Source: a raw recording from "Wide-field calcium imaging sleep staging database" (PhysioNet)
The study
A collection of GCaMP recordings from 12 mice at 16.81 Hz, divided into 10 s epochs that the authors scored as wake, NREM, REM or artefact. It pairs cortical calcium imaging with sleep staging.

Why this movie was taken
It is one minute of one recording among many, from mouse Ms8, picked to hold a change of state if there was one, not for what it shows; it may be uneventful. Live widefield GCaMP imaging of the whole dorsal cortex, as processed by the authors; single cells are not resolved. The authors' scores are REM 0-20 s, NREM 20-30 s and awake 30-60 s. Single grey panel: mid-grey is baseline, white +4.1%, black -4.1%; outside the brain is also black. The front of the brain appears to be up. 504 frames cover 0 to 60 s (about 0.12 s apart), each the mean of 2, enlarged 4-fold. Contrast is fixed within this movie but differs between movies. The whole-brain mean appears to have been removed, so shared slow waves are hidden and regions can look opposed. No stimulus is stated; genotype and scale are not given.

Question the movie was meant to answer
Does the spatial pattern or timing of cortical calcium signal differ between the scored states, and if so where and when?

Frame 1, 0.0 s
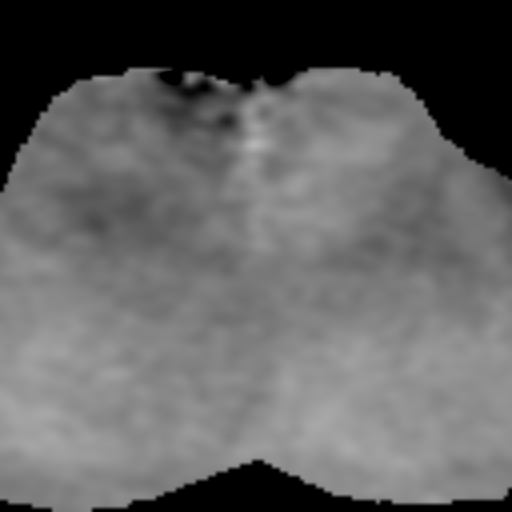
The dorsal cortex of both hemispheres lies in view, with motor areas toward the front, somatosensory cortex behind and lateral to them, and retrosplenial and visual cortex at the back. When cortical neurons fire or receive strong input, calcium enters and GCaMP brightens, so each point reports the pooled activity of many cell bodies and their neuropil, smoothed by the indicator's slow decay. Thalamic input, long-range and callosal connections, and brainstem and forebrain neuromodulators set how these areas fire together. In other work, NREM brings alternating up and down states that travel as slow waves, whereas high acetylcholine with low noradrenaline supports the more activated cortex of REM. The recording asks whether regional patterns change as REM gives way to NREM and then waking.

The authors score this moment as REM. Posterior cortex on both sides sits slightly above baseline, while a band of probably somatomotor cortex sits below it, more strongly in one hemisphere. This could be visual and retrosplenial cortex being relatively more active in REM, as reported elsewhere, but one frame cannot show that. With the whole-brain mean removed, the low band need not be silent. The sharp spots at the frontal midline are probably vessel or edge signal rather than neuronal activity.

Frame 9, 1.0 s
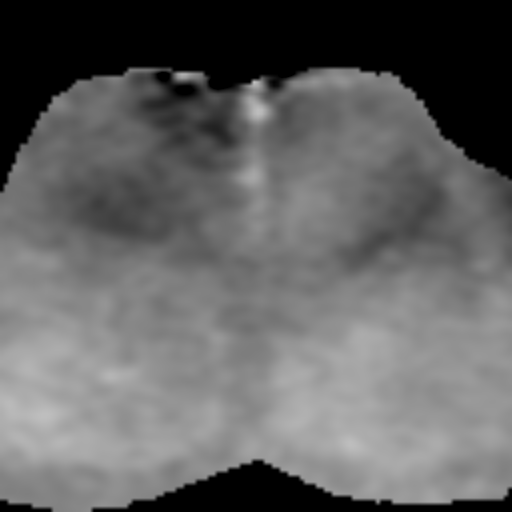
The cortex holds the same front-to-back division throughout this second of scored REM. Posterior cortex on both sides stays above the whole-brain mean, and a lateral somatomotor patch in each hemisphere stays below it. The contrast strengthens at about 0.1 s, softens near 0.5 s and is strong again by 1.0 s, with no front travelling across the cortex. That suggests a sustained regional bias with brief fluctuations, rather than one passing event.

The second low patch also becomes clear, but the first stays about half a percent deeper, so a hemispheric asymmetry rides on the bilateral pattern. Callosal links and shared thalamic or neuromodulatory input could let the two sides deepen together. Cholinergic drive probably favours posterior cortex, while the somatomotor areas receive less input in a paralysed, sensory-gated animal, but this is a guess. Mean subtraction would also make the front look low if only the back rose. The flickering frontal midline line follows the probable course of the sagittal sinus, which fits a vascular source.

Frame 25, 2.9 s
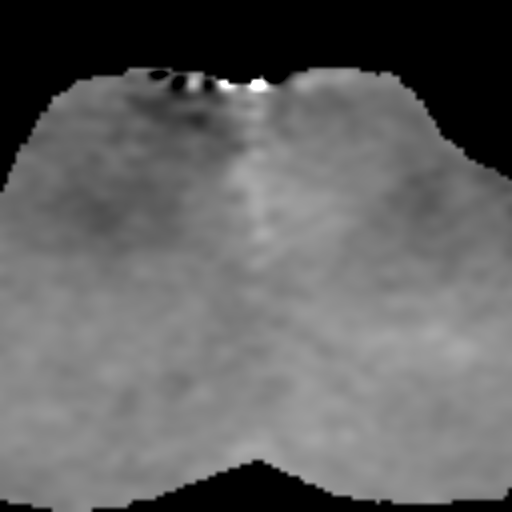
The front-to-back division relaxes over these two seconds of scored REM, as cortical areas drift closer to the shared mean. Posterior cortex stands clearly above it until about 1.3-1.6 s, then weakens unevenly, and the lateral somatomotor patches are shallower by 2.9 s. The contrast falls by about a third from its peak near 1.3 s, and small rebounds on the way argue for a fluctuating regional balance rather than a switch of state. Mean subtraction couples front and back, so the frames cannot tell whether posterior neurons quieted or frontal ones became more active.

Medial frontal cortex beside the midline, probably secondary motor, stays higher in one hemisphere throughout and climbs steadily, to about 0.7% above the mean at 2.9 s, while its counterpart remains below the mean. The low lateral patch stays broader and deeper in the opposite hemisphere. Local recurrent activity could let these motor subregions vary separately despite callosal coupling, but uneven optical or blood-related signal could also contribute.

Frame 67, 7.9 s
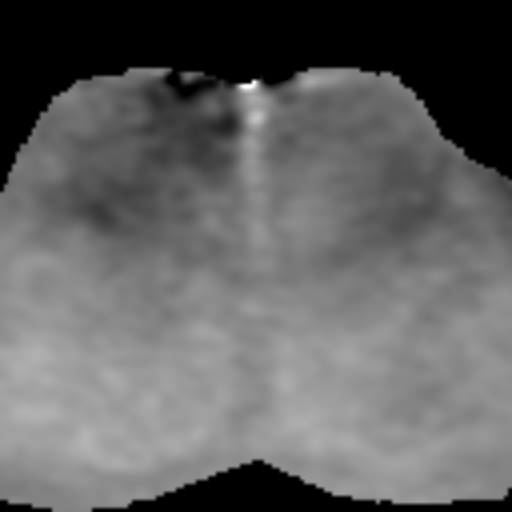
The cortex rebuilds its front-to-back division over several seconds of scored REM, so the weakening at 2.9 s was a temporary swing in regional balance. At 3.7 s medial frontal cortex in one hemisphere is still relatively high, along with a posterolateral patch on the same side. Both fade by about 5.4 s. The lateral somatomotor patches deepen on both sides at about 5.5 s, ease near 6.7 s and deepen again by 7.2 s. By 7.9 s posterior cortex stands clearly above them, most strongly in the opposite hemisphere.

This stepped, largely bilateral change probably reflects slowly varying neuromodulatory or thalamic drive acting on both hemispheres, with local circuits adding the one-sided differences. Mean subtraction still hides which end moved.

The midline streak darkens below the mean at about 3.0-3.5 s, and faint vein-like lines in posterior cortex darken with it, while the medial frontal patch persists. That favours a cortical source for the patch and a vascular one for the streak. The vessels darken just as the division is weak, so a rise in blood volume, or a cortex-wide brightening that leaves vessels relatively dark, could contribute to the swing.

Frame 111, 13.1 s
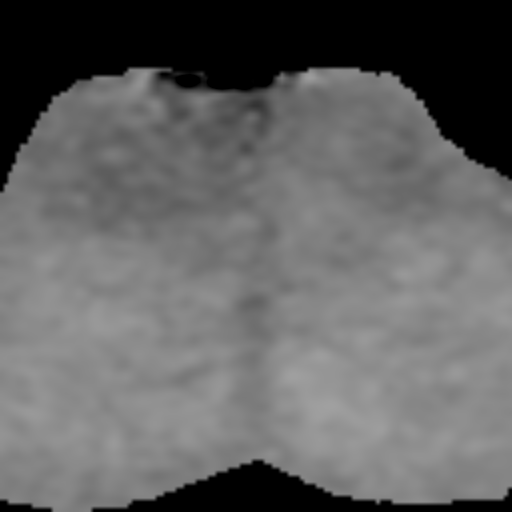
The cortex swings to its strongest front-to-back division so far, then loses most of it within about two seconds, all inside scored REM. Visual and probably retrosplenial cortex stand well above the mean on both sides from 9.7 to 11.3 s, while matching lateral somatomotor patches sit below it, a difference of up to 3%. The division weakens by 12.3 s and is down to about a quarter of that at 13.1 s.

The matched sides suggest shared thalamic or neuromodulatory drive, or callosal coupling, waxing and waning over seconds. In other mice, occipital and retrosplenial activation in REM also comes as transient events and is stronger in phasic than in tonic REM [PMC9653484]. The flat map means regions depart little from the mean, not that neurons are silent. Because scoring used 10 s epochs, a brief lapse would not change the label.

Medial frontal cortex is again relatively high in one hemisphere at 10.5 s and low in the other, so the frontal asymmetry recurs. The midline streak is still visible at 12.3 s but turns darker than the mean by 12.9-13.1 s, and vein-like lines in posterior cortex darken too. More blood in the vessels could do this. So could a cortex-wide brightening, which mean subtraction would convert into dark vessels and a flat map.

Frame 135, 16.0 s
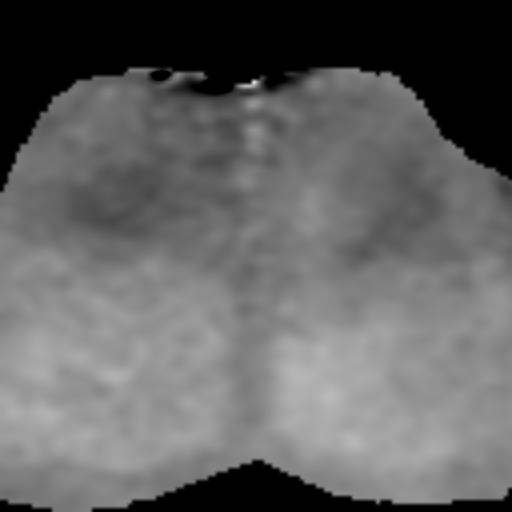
The cortex stays near its flat, shared-mean pattern for about a second, then rebuilds the front-to-back division while still in scored REM. The lateral somatomotor patches begin to separate around 14.1-14.6 s and are clearly low by 15.5 s, whereas posterior cortex rises most obviously between 15.5 and 16.0 s. Frontal change seems to lead, but mean subtraction prevents reading this as signal passing from front to back. A further recurrence within REM fits waxing and waning thalamic or neuromodulatory drive, not a lasting change of state.

One hemisphere's medial frontal cortex, probably secondary motor, is relatively high from 14.1 s and clearest at 15.5 s, bordered laterally by a low crescent. The opposite low area reaches nearer the midline. By 16.0 s the high patch has shrunk and the lateral patches match better, so local motor activity probably varies on top of the bilateral rhythm.

The midline streak and the vein-like lines are darkest near 13.3-13.5 s, when the map is flattest, and climb back toward the mean as the division returns. Blood volume, or a cortex-wide signal removed with the mean, may therefore take part in this cycle.

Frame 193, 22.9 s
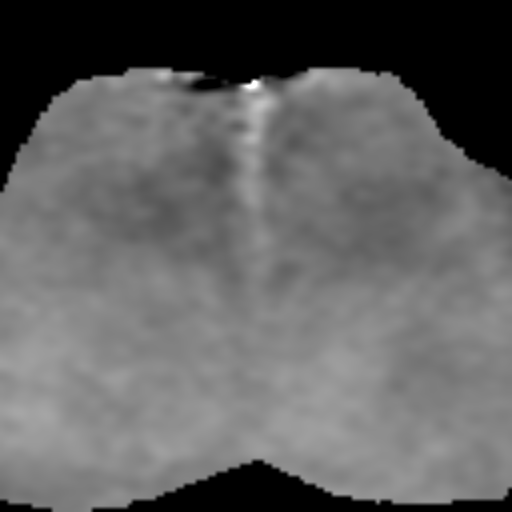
The cortex carries its front-to-back division across the 20 s boundary at nearly full strength, then relaxes it inside scored NREM. Posterior cortex dips slightly near 18 s and stands well above the shared mean again at about 20.0-20.5 s. The contrast then falls by roughly a third between 21 and 22.9 s, as the somatomotor patches become shallower. The relatively high medial frontal patch in one hemisphere fades after 19.4 s. Falling cholinergic drive at the end of REM could reduce the posterior bias a second or so after the scored boundary, but the division also collapsed at 13.1 s within REM, so this is not yet a NREM signature. Any slow waves shared across the cortex would be hidden by mean subtraction.

The frontal midline streak strengthens and lengthens backward from about 20.4 s, and the vein-like lines that were darker than their surroundings through late REM lose that contrast. In other work, cerebral blood volume is highest in REM and falls within seconds of waking from it, whereas REM-to-NREM changes were too rare to measure [PMC7758068]. Less absorption along the vessels could produce both changes here, though motion remains possible.

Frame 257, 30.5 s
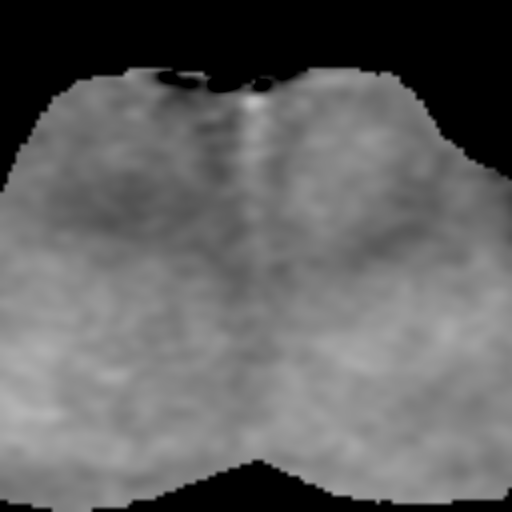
The cortex keeps a weaker front-to-back division through scored NREM, lowest at about 26.8-28.0 s, then strengthens it around the scored awakening. By 28.8 s the somatomotor patches are deeper again, with posterior cortex higher, and the contrast is stronger at 30.5-30.8 s. Arousal may have begun before the 30 s boundary, since 10 s epochs cannot time it, but a similar map appeared in REM, so the division alone does not identify the state.

A small alternation at about 1.4 Hz, front against back, is now more regular than it was early in REM. All posterior cortex moves together and nearly all frontal cortex opposite to it, with no progression across either. A delta rhythm would fit NREM, but the sinus moves with the front, so breathing or an undersampled heartbeat could produce it after mean subtraction.

Frontal motor cortex in one hemisphere rises laterally from about 26.5 s to a peak at 28.0 s. The raised area then extends toward the midline by 28.4-30.5 s as its lateral part wanes, inside a low crescent; its counterpart stays low. Local motor circuits probably become more active on that side, though mean subtraction leaves absolute activity unknown. The midline streak persists with the same quick flicker.

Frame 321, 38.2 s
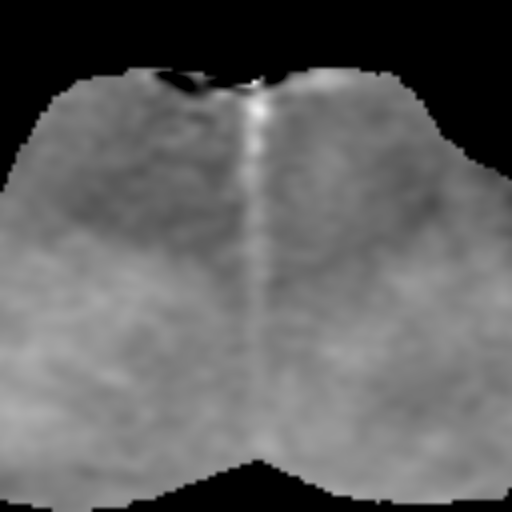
The cortex strengthens its front-to-back division early in scored waking and then lets it run down. Contrast peaks near 31.5-32 s and eases from about 35 s to roughly half that by 38.2 s, while the low territory becomes more uniform across frontal cortex. The relatively raised motor patch in one hemisphere shrinks toward the midline by 33.0-34.4 s, persists until about 35 s and is faint by 38.2 s, so local motor activity there probably outlasted the awakening by several seconds. Arousal input from noradrenergic and cholinergic neurons could set this balance, but one short bout cannot establish it. The 1.4 Hz alternation between front and back continues from NREM, so that rhythm does not stop at the scored awakening.

Posterior cortex also becomes less uniform. A lateral patch of probably visual cortex on the side of the raised motor patch dips from about 32.5 s, while the opposite lateral posterior cortex, probably somatosensory or association, rises to about 1.4% at 34-34.5 s. Sensory drive may be diverging between the two sides, or vessels may be changing.

The midline streak strengthens and reaches the back by 38.2 s, and vein-like lines begin to turn bright from about 35 s. A delayed fall in blood volume after waking would fit, though motion remains possible.

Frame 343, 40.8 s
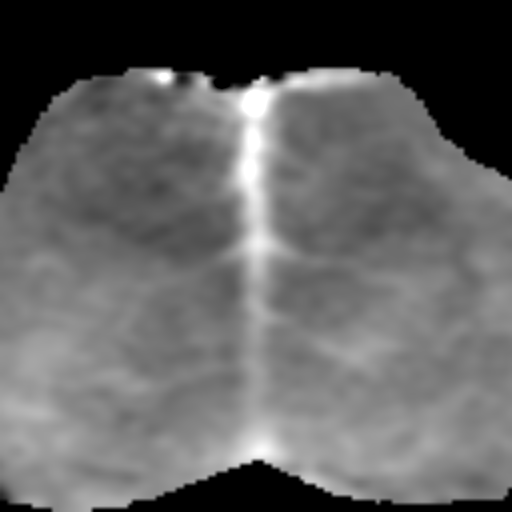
The cortex stays steady until about 40.0 s, then changes abruptly within scored waking, with the fastest change in the vasculature rather than the neurons. At 40.2 s the frontal part of the probable sagittal sinus doubles its brightness within about 0.1 s and brightens along its length and at its posterior end. By 40.8 s side branches stand out where veins probably join it. That branching favours a vascular source over cortical calcium. Such an onset is too fast for a blood-volume change alone, so the slow fall I favoured at 38.2 s is not a sufficient explanation. A body movement could shift the brain or briefly squeeze blood from the veins, but behaviour is not shown. A cortex-wide signal drop would also raise the sinus after mean subtraction.

Frontal cortex sinks further, the faint medial motor patch is lost by 40.8 s, and medial posterior cortex, probably retrosplenial, falls, more in one hemisphere, while lateral posterior areas stay higher. Local activity may be changing there, but subtracting a mean altered by the vessels could lower tissue too.

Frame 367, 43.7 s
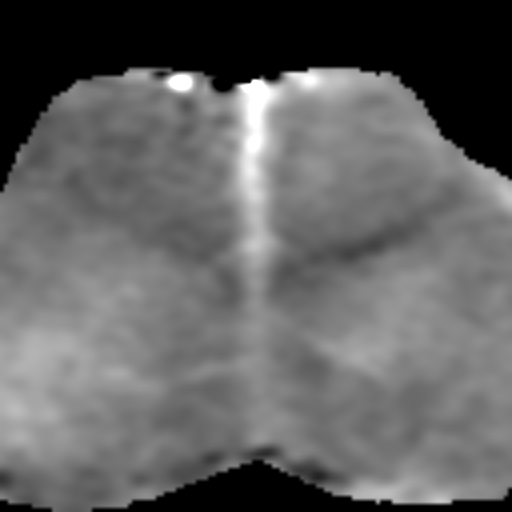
The vascular and edge disturbance first deepens and then partly subsides during scored waking. From 41.0 s a dark band lines the rear margin and the frontal edge is bright, while the probable sagittal sinus reaches the display limit at about 41.2-42.1 s. The rear band and the bright posterior end of the sinus fade between 42.2 and 42.7 s. The side branches almost vanish for a single instant at 41.8 s and are back 0.1 s later. Such rapid, linked changes at vessels and edges favour a brief brain shift more strongly than I did at 40.8 s. The rear margin darkens again from about 43.4 s, so movement may not be over.

Frontal cortex on both sides sits low in front of sharp oblique borders that meet at the bright node on the midline. Cortical activity rarely ends so sharply, so displaced tissue or bone margins probably shape this division.

Lateral posterior cortex, probably somatosensory or parietal, stays raised on both sides, more persistently in one hemisphere. Movement-related sensory input could drive it, but behaviour is not shown. In the opposite hemisphere, frontal cortex climbs back past the mean by 43.7 s, while visual cortex weakens. A thin dark arc strengthens along that border; its vessel-like course suggests dilation or displacement rather than local neuronal quieting.

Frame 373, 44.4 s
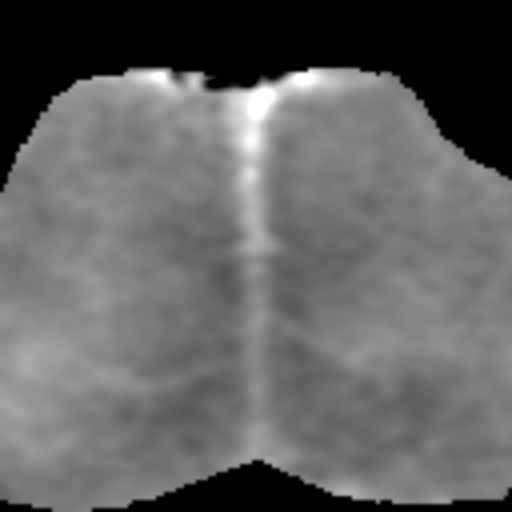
The cortex settles toward the shared mean within scored waking, mostly in one step that fits the brain moving back into place rather than neurons changing their firing. Until 43.9 s, one hemisphere's frontal cortex stays low in front of a sharp oblique border, with a dark arc at the matching position opposite. The frontal sinus drops by more than 1% at 43.9 s. By 44.0 s the arc has largely faded, the dark front and rear margins have mostly cleared, and the low frontal tissue has risen by half a percent. The arc returns weakly at 44.1 s and is nearly gone by 44.4 s, so the relaxation is not perfectly smooth.

This coordinated reversal favours displacement over the vessel dilation I allowed at 43.7 s. The paired borders meet at the midline node and could even be the coronal suture, if the skull was left intact.

The sinus partly rebrightens by 44.4 s and the posterior vein-like branches barely change through the step, so a blood-volume component may outlast the movement. Lateral posterior cortex remains slightly raised, while probable visual and retrosplenial cortex becomes relatively lower on both sides, possibly a real regional change, though mean subtraction leaves its direction uncertain.

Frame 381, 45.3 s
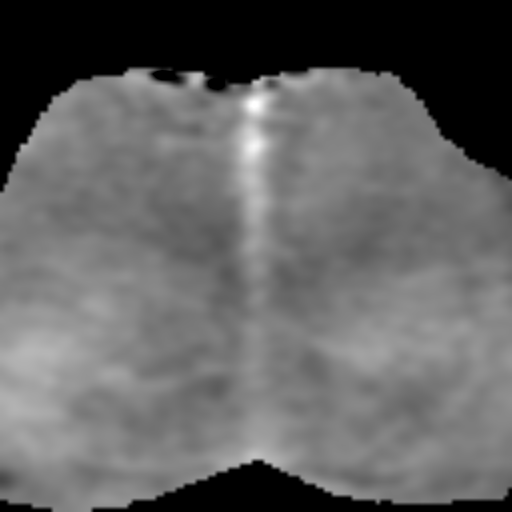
Cortical areas hold a mild, bilateral front-to-back division during scored waking. Lateral posterior cortex, probably somatosensory or parietal, stays higher than the rest through 45.3 s, strongly in one hemisphere and weakly in the other. Medial cortex beside the midline, probably motor, remains below the mean and wavers from moment to moment. The persistent posterior rise is more convincing than these brief frontal dips and could reflect sensory drive or arousal input shared between hemispheres, though mean subtraction could also raise one region as the other falls.

Probable visual and retrosplenial cortex moves partway back toward the mean by 45.3 s but stays below it on both sides, so part of the relative drop noted at 44.4 s remains.

The sinus flickers quickly and dims mainly toward the front, and its side branches weaken by about a quarter but stay visible at 45.3 s. That slower decline, after the abrupt step at 44.0 s, fits a blood-volume component recovering after movement. Flicker along the frontal edge means small residual brain motion cannot be excluded.

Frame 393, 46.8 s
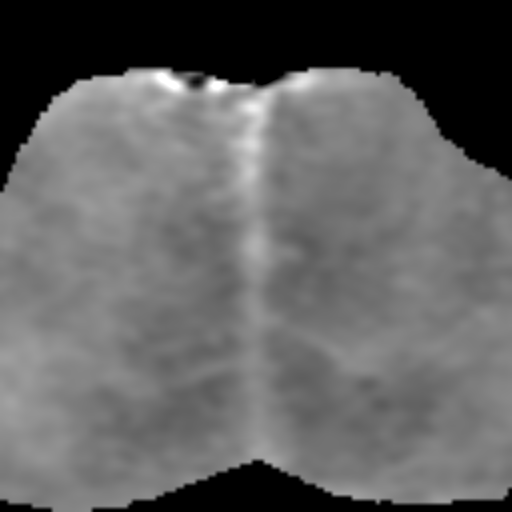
The cortex changes its regional balance during scored waking, from a mild front-to-back division toward a medial-to-lateral one. Frontolateral cortex in one hemisphere, probably motor and anterior somatosensory, climbs gradually from about 45.5 s, passes the shared mean near 46.2 s and is about 0.4% above it by 46.8 s. Medial motor cortex stays low on both sides. Lateral posterior cortex weakens on both sides, keeping a modest rise in the hemisphere of the frontal climb and reaching the mean in the other, while probable retrosplenial and medial visual cortex sinks on both sides by 46.8 s. Lateral sensorimotor circuits may be receiving more input in the awake animal, but mean subtraction could make medial areas fall simply because lateral ones rose.

The vein-like branches stay bright and restrengthen slightly from about 46.0 s, so the blood-volume recovery I favoured at 45.3 s has stalled. Renewed flicker along the frontal margin makes small brain movements a plausible contributor, though the slower tissue change is less easily explained by them.

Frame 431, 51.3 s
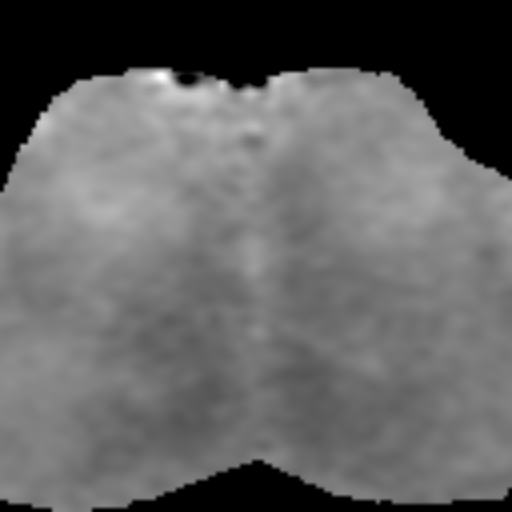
The awake cortex completes a slow reversal of its regional balance, with frontolateral areas now above the shared mean and medial posterior areas below it. The change builds over about five seconds. At 47.5-48.3 s, lateral posterior cortex is still modestly raised in one hemisphere and near the mean in the other, and medial motor cortex is low, mainly in that second hemisphere. From about 49.3 s the remaining posterior rise fades. Frontolateral cortex, probably motor and anterior somatosensory, is raised by about 0.9% in one hemisphere and 0.6-0.7% in the other by 50.6-51.3 s, while probable retrosplenial and medial visual cortex stays low. Shared thalamic or callosal input may be recruiting both sensorimotor areas, one ahead of the other, but mean subtraction hides which end moved. Having appeared late in waking, this reversed map is not a signature of the whole state.

The sinus and its side branches fade mainly between 49.0 and 50.6 s, and a small dark spot replaces the bright frontal sinus. This slower loss fits returning blood volume better than an abrupt brain shift. The reversal began before the fading, so refilling alone does not explain it, although uneven blood absorption could still shape the pattern.

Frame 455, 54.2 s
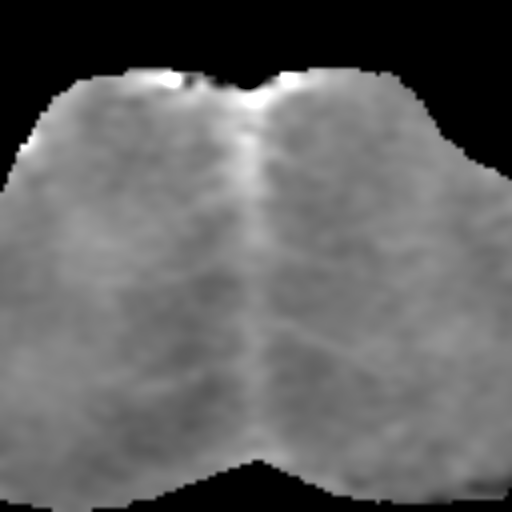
The awake cortex gradually gives up its reversed regional balance, and then an abrupt disturbance, probably vascular or movement-related, begins. Frontolateral areas, probably motor and anterior somatosensory, stay raised on both sides until about 52.2 s, then fade toward the shared mean by 53.2-53.7 s. In one hemisphere a weak raised patch remains slightly farther back, probably over somatosensory cortex. Probable retrosplenial and medial visual cortex stays low but evens out, more completely in the opposite hemisphere. Sensorimotor input may be waning after a few seconds of shared recruitment, though mean subtraction still hides which region moved.

Between 53.7 and 54.2 s the frontal sinus brightens sharply, the whole midline follows and vein-like branches stand out. One lateral margin had already brightened near 53 s, and a rear corner that had been dimming for several seconds darkens further by 53.7 s, so a brain shift may have come first, as suspected near 40 s, perhaps with venous blood squeezed out. The branches also reappeared briefly at 51.8 s, so the vascular fading I described at 51.3 s was not a steady recovery.

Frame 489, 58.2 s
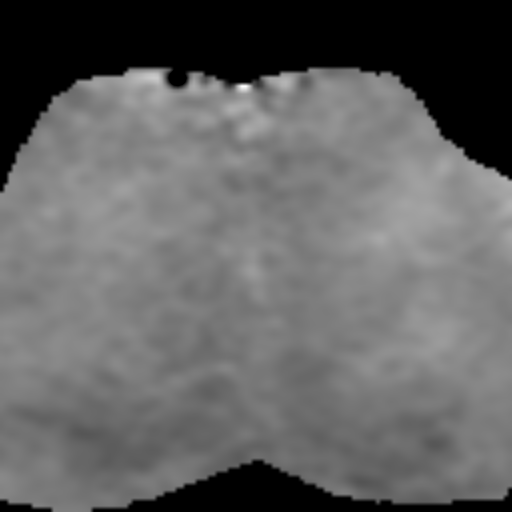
The awake cortex nearly loses its reversed regional balance at 55-56 s, during the disturbance, and regains it as the disturbance dies away. At 55.8-56.2 s lateral posterior cortex, probably somatosensory, is raised on both sides. By 57.5-58.2 s that rise is weaker, frontolateral areas stand about 0.6-0.8% above the shared mean on both sides, and visual cortex is low on both sides, with the low zone reaching farther laterally than at 51.3 s. Sensorimotor areas may again be receiving more drive than visual areas, but mean subtraction and returning blood could produce a similar map.

The sinus flickers strongly from 54 to 57.5 s, dimming and rebrightening within fractions of a second, and is nearly gone by 58.2 s. One lateral margin flips from bright to dark by 55.5 s as the rear margin darkens, so repeated brain shifts are more likely than the single shift I implied at 54.2 s. The vein-like branches hold steady through this flicker, outlast the rear-edge darkening and fade mainly after 56.9 s, consistent with slower blood-volume recovery.

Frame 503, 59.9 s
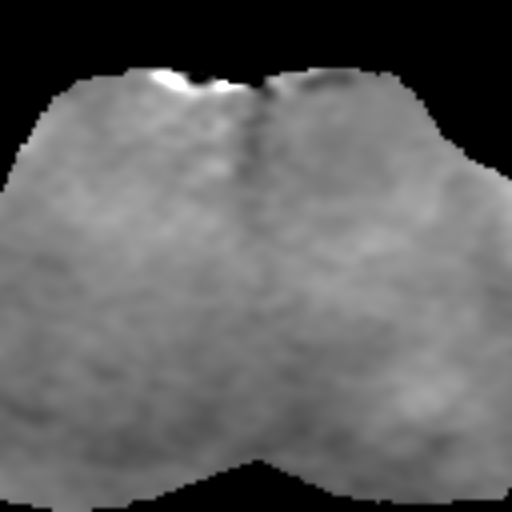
The awake cortex ends the minute holding its reversed regional balance at a steady level. Frontolateral areas, probably motor and anterior somatosensory, are raised on both sides from 58.4 s, and by 59.6-59.9 s the raised zone reaches nearer the midline. Probable retrosplenial and medial visual cortex stays low. Shared sensorimotor drive could produce this recurrence, though mean subtraction still hides which end moved. In one hemisphere, a compact patch near the lateral border of visual cortex rises from about 58.5 s to 0.6-0.7% by 59.9 s without a clear counterpart, perhaps from local sensory or association input, so the bilateral visual low at 58.2 s was not lasting.

The frontal sinus turns dark from 58.8 s and the darkening extends backward, while its central bright remnant fades by 59.6 s and the vein-like branches are almost gone. Blood refilling and absorbing more light would fit, but the flickering frontal edge keeps motion possible.

In this minute the reversed map appears clearly only late in scored waking, whereas the front-to-back division occurs in all three states, so neither identifies a state reliably.

